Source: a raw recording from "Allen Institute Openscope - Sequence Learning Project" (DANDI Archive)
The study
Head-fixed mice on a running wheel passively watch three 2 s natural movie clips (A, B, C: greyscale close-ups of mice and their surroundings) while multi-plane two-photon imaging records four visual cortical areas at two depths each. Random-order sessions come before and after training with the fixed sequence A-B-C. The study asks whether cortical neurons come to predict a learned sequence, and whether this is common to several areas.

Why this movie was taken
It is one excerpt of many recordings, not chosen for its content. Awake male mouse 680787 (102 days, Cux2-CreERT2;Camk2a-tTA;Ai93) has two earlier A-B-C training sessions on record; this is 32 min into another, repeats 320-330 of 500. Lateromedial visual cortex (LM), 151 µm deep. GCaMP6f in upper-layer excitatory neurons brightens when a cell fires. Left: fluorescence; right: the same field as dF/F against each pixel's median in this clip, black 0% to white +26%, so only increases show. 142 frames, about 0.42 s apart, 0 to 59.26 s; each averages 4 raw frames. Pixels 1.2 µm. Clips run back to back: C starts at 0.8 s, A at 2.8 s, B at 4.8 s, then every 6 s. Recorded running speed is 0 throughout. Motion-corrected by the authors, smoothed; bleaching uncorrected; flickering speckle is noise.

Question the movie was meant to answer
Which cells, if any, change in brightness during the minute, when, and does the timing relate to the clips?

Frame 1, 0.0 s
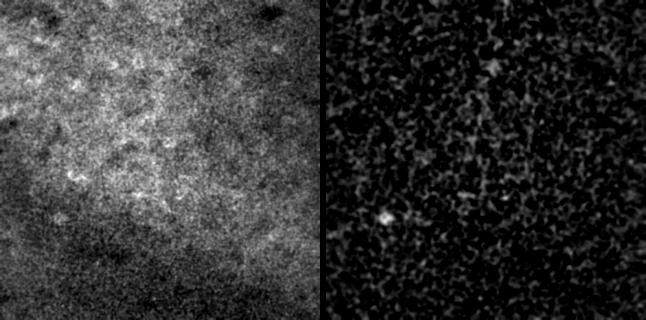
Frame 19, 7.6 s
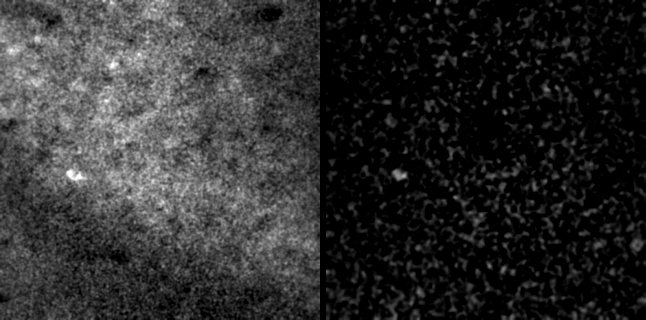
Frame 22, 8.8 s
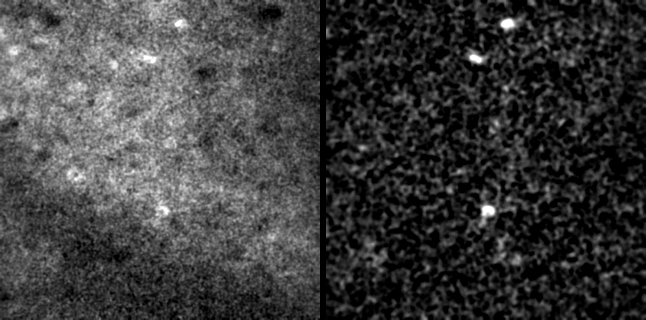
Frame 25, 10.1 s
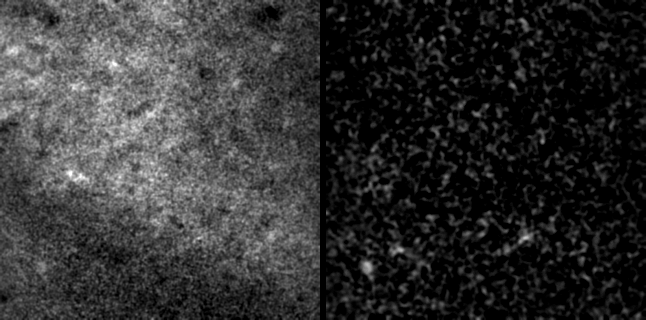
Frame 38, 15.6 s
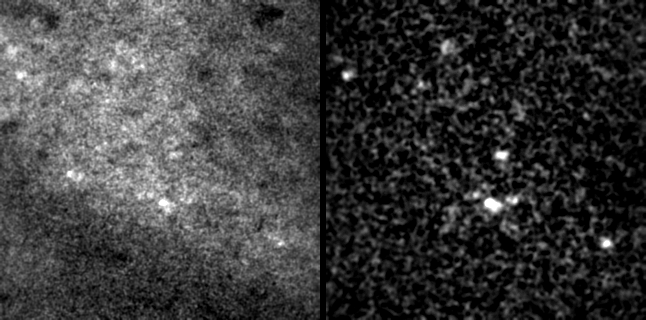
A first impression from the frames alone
Late-B neurons may fire in a repeatable order: dim-margin cell, then band cell, then edge cell. Seen: the dim-margin cell is raised one frame before the band cell at 0.0/0.4, 18.1/18.5 and 42.0/42.4 s, and my notes record the same at 12.2/12.6, 48.3/48.8 and 54.2/54.6 s. A faint patch sits at its position at 30.3 s, just before the weak band response at 30.7 s. The edge cell rises with the band cell at 12.6 s and one frame after it at 6.3/6.7 and 24.4/24.8 s. The lead holds whether either cell is strong or weak. It also makes the dim-margin cell more reliable than the summary suggested. Established: a lag of about 0.4 s is far longer than a local synaptic delay. Inference: the simplest cause is successive features of late B, each driving a different cell. An internally generated short sequence, the form a learned prediction could take, is the more interesting alternative.

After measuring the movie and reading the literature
Three neurons take turns late in one clip
In one minute from one mouse, one neuron led a second in all 7 measurable showings of a movie clip and a third in all 4, by a fraction of a second, most simply because each follows its own moment of the picture; what drives them was not tested.

The tests that would decide the cause could not be run: full-rate traces over all 500 repeats, a random-order session before training, and the picture content itself. One test came out against simple independence and is given below.

What is seen: in a minute of lateromedial cortex from one mouse, three neurons fire late in clip B and nowhere else; of 94 frames outside the window 1-3 s after B onset, none exceeds z=3 in any of them. They fire in order. The dim-margin cell leads the band cell in 7 of 7 measurable repeats and the edge cell in 4 of 4. Frame by frame, five of the six listed pairs hold; 48.3/48.8 s does not, 30.7 s is within noise, and 6.3 s is a tie. The first step is 0.27 s if both cells' indicator rises equally fast. Were it much slower in the band cell it would be 0.13-0.15 s and positive in 5 or 6 of 7, so that step is less secure than dim-to-edge. Averaging four raw frames does not create it: at zero true lag the band cell would appear later in about 21% of repeats.

Does one cell hand over to the next? The band cell fires when the dim cell is silent, and dim strength predicts neither partner. Re-paired across repeats, the band cell is still later in 94% of pairs. Eight days later, with clips in random order, the same dim cell led the same edge cell in 4 of 4 showings with both, two of them weak for dim; both were absent in two showings after grey, although a neighbouring contrast cell fired in one of those. The band cell fired once in seven, so its place there is untested.

Against independence: dim and band onsets vary together over the seven repeats (0.60, p=0.034), falling to 0.39 without one repeat; frame phase also biases the band estimate (r=0.56). A shared shift is possible, and a chain learned earlier and evoked by B is not excluded, since the random session followed training.

Clip-locked cells are common in this mouse: selected on even cycles, 11 of 14 and 23 of 27 kept their phase on odd cycles, against 6 of 20 in another mouse, near chance. Fixed times at different moments give ordered pairs. Nearest known is PMC8397750: precise, gain-variable movie episodes in mouse V1. What is left is a small instance in LM of a sequence-trained mouse. I hold clip locking at about 78%; the picture features are inferred, and nothing is claimed beyond these three cells.

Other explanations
1. Internally generated or learned chain, about 10%. For: onset covariation p=0.034, n=7, fragile. Against: a later cell fires without the earlier one; no dim-band or dim-edge amplitude coupling; dim-edge order kept in random order. Not excluded: a chain learned earlier and evoked by B itself, since the random session followed training; no pre-training movie was available.
2. Shared gain or timing change on top of clip locking, about 30% as an added, non-exclusive part. For: onset correlation; band-edge amplitude Spearman 0.68, p=0.03, one of five pairs uncorrected, both declining over the minute; dim and edge absent in 2 of 2 B showings after grey. Against a general effect of grey: the contrast cell at (64,98) fired in one of those two (dchi2 51).
3. Expectation of clip C, about 4%. Against: dim and edge fired when C was unpredictable. Untested for the band cell, seen once in 7 random B showings.
4. Artefact, about 8%: unequal indicator kinetics could shorten the dim-band lead to 0.13 s and reverse 2 of 7; it does not remove dim-edge. Four-frame averaging at zero true lag would give a later band frame in about 21% of repeats. Raster time is at most about 0.1 s per raw frame; drift is about 0.2 px.

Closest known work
Nearest: PMC8397750 (opened, passages): mouse V1 cells fire in precisely timed, stochastic episodes during repeated natural movies; Fig. 2b caption orders episodes by latency; timing stable, gain unstable over weeks. Same: fixed clip times, variable strength. Left as new: only LM, A-B-C-trained mouse, these three cells.
PMC10619982 (opened, passages): movie-fields in LGN, V1, AM-PM; many scrambled-frame responses rearrange to the continuous ones. Differs: electrophysiology, 30 s movie.
PMC10849505 (opened, passages): V1 cells sorted by peak time; training shifts 'time fields' toward transitions. Differs: V1, brief static elements.
PMC10212951 (opened, passages): stimulus-specific rank orders in monkey cortex to stationary images, attributed to recurrent priors; closest to rival 1.
PMC8397766 (abstract only): drift of movie responses in V1.

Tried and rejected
Not runnable: full-rate deconvolution over 500 repeats; comparison with random order before training; clip content. Two cells in the band patch: NMF found one dominant soma. Tiling: the first test (8 of 20 and 22 of 30 cells) could be circular, so cells were re-selected on even cycles only: odd-cycle peak within one bin for 11 of 14 (chance 3.0) and 23 of 27 (chance 5.8); in another mouse, 6 of 20 (chance 4.3). Edge covariation: too few repeats. Amplitude coupling with (64,98): none significant.

